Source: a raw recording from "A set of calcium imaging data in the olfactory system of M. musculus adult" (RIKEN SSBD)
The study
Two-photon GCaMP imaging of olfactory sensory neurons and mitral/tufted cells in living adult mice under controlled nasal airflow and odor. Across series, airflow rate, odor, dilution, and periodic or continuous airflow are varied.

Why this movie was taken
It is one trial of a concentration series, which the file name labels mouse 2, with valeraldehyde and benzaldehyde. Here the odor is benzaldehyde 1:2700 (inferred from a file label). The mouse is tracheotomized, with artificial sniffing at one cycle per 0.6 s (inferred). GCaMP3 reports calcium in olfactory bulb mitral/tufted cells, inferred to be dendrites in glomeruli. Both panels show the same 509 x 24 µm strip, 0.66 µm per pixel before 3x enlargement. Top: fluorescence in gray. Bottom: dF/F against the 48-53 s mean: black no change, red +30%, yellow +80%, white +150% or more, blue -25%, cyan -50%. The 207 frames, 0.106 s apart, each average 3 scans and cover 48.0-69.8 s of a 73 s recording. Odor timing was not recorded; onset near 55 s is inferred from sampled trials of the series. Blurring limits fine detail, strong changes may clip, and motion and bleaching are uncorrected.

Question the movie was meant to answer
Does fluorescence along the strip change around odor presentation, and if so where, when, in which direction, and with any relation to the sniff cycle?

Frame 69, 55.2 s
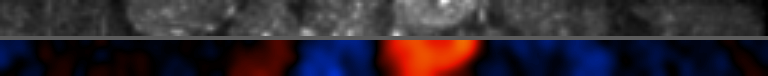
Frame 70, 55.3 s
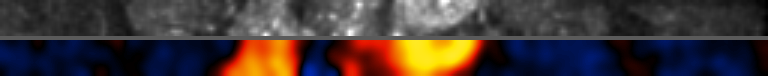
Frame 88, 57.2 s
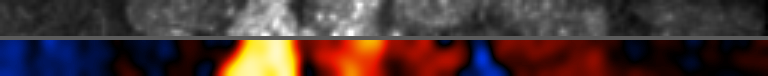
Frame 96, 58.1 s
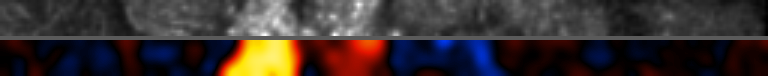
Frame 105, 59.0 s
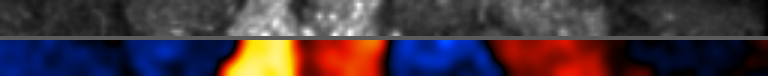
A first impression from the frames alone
A bright punctum inside the central glomerulus has the weakest relative odor rise, is among the first parts to go low, and has the deepest undershoot. Seen: before odor this element is the brightest part of the central glomerulus, and in a pre-odor trough (49.8 s) it dips deeper than its surroundings. At 55.3-56.7 s its dF/F is lower than the ring of neuropil around it. At 57.2-57.3 s it is already at or below baseline while much of the surrounding glomerulus is still above. From 59 s to the end it is the deepest point of the strip, well beyond -25%, and it no longer stands out in the grey image. Inference: it may be a cell body or thick dendrite with high tonic calcium before odor, so it has little headroom and much to lose when firing stops. Depolarization block or strong cell-specific inhibition are alternatives. This shows that the glomerulus is not uniform.

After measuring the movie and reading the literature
Bright spot in a glomerulus loses resting glow
In one smell-processing unit of one mouse, a roughly 10-micrometre bright spot that pulsed strongly with every artificial sniff brightened about as much as its surroundings during odor, then fell about three times further below its starting level, in both of the two trials examined.

Untested first: the spot was not filled, patched or scanned in depth, raw detector values were unavailable, and no trial without a response was available. The sample is one element in one glomerulus of one mouse, in two of two trials.

Mitral and tufted cells of one glomerulus share sensory input, and a glomerulus is often measured as one unit. Here one bright, roughly 10 um spot departs from its surroundings, as the first reader saw. Before odor it pulses with each sniff at 12% of its brightness, against 8% in nearby neuropil. Benzaldehyde raises it by 72%, against 89% for the rest; in absolute units its rise is slightly larger, so the weak response is a matter of a high starting level. It then settles at -34% against -19%, and none of 139 surrounding pixels is as deep. Valeraldehyde gives the same pattern, -28% against -11%, with the spot bright again beforehand.

It crosses baseline about 0.4 s before the median surround, but its decay is no faster: half the fall takes 1.16 s in both, and 90% takes longer in the spot. The early crossing follows from its lower relative peak and lower endpoint.

Processing could contribute. The file averages three scans, blurs dF/F over 4 um, leaves detector offset in, and clips the gray top row at peak. Blur would lessen the contrast, and rows without clipping agree. Uncorrected offset dilutes dim pixels and may exaggerate relative depth, but absolute loss is also 2.6 times larger and offset would enlarge the rise. The strip edge cuts the spot; in-plane drift is at most 0.5 um, while a local axial shift is not excluded.

After the odor response, sniff pulsing in this glomerulus falls to noise while five other regions still pulse, so airflow continued. Away from the spot, places with stronger pulsing sink further (rho 0.89 and 0.76). Yet baseline brightness predicts this equally well, the relation falls to 0.51 and 0.31 when brightness is held constant, and it is weak in another glomerulus (0.44, partial 0.15) though present in a third (0.73, partial 0.54). I infer, at about 0.6, that the spot is a cell body or thick dendrite whose sniff-driven tonic calcium is lost after odor. Whether reduced sensory drive or inhibition removes it is untested.

The nearest opened paper, PMC6597857, reports diversity among sister cells of a glomerulus and baseline-dependent visibility of suppression. What remains new is one reproducible example of a long post-odor low phase in a cell-sized element. The source paper could not be read.

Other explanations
1. Indicator saturation limits the element's odor rise (contributes: about 0.35; sole cause: <0.05). The element-versus-ring plot is steeper during baseline sniffing than during odor, as saturation predicts. It cannot deepen the fall. At matched ring brightness the element is lower after odor than before (0.47 against 0.55, 1 decay frame; 0.46 against 0.52, 4 frames), which a fixed nonlinearity does not give; few frames.
2. Detector saturation: untestable in the rendered file. Sniff dips remain visible at peak; the deep fall needs another cause.
3. Brighter label rather than higher calcium (about 0.2 for the within-glomerulus gradient). Brightness predicts undershoot as well as sniff amplitude does. Against it for the element: label alone gives equal relative changes, yet its relative sniff modulation and loss are larger and its relative rise smaller.
4. Constant background diluting dim pixels (<0.1 alone): deepens relative undershoot in bright pixels, but would also enlarge the relative rise. It may inflate the fractional gradient.
5. Focus shift (about 0.08): in-plane shift at most 0.3 um in main, 0.5 um in the second movie. Most other bright spots keep 70-170% of their excess; spots at columns 119, 124 (main) and 187 (second) keep less. Local axial shift is not excluded.
6. Cell-specific inhibition (about 0.2, can coexist): would give a low phase; the unchanged half-fall time offers no support for an extra early suppression. Depolarization block (<0.05): expected with high, not low, calcium.
7. Bleaching (<0.03): bright again in the other trial.

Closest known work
Nearest: PMC6597857 (passages opened). Sister tufted cells of one glomerulus differ in inhalation-linked timing, and detection of suppression with GCaMP depends on each cell's baseline activity. Same: diversity inside a glomerulus, dependence on baseline. Left as new: a lasting post-odor low phase of one cell-sized element, deeper than its neuropil, seen in 2 of 2 trials. That is an example, not a principle.
PMC8059884 (passages opened): suppressive MT calcium responses often co-occur with glutamate below baseline. Candidate cause; glomerular level.
PMC5890244 (passages opened): sister M72 MT cells show excitatory and inhibitory responses to one odor; spikes, first sniff only.
PMC13116878 (passages opened): glomeruli differ in basal activity, partly airflow driven, allowing graded decreases; between glomeruli, not inside one.
PMC3610170 (passages opened): glomerular GCaMP2 in M/T cells; no match in the passages read.
PMC6175855 (abstract only): neuropil and cell output of one glomerulus differ.

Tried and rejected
My first reading, that the element drops out sooner: rejected as separate dynamics; half-fall time is equal or slightly longer, and the early crossing follows from a lower relative peak and lower endpoint. Sniff amplitude as sole predictor of undershoot: rejected, brightness does as well. Weak response in absolute units: rejected. Every bright spot undershoots most: rejected. Display clipping as cause: rejected outside the top row. In-plane drift: rejected. Airflow stopping: rejected, other glomeruli still follow sniffs. Late discrete events: clear only in the second movie. First script failed on a missing module.

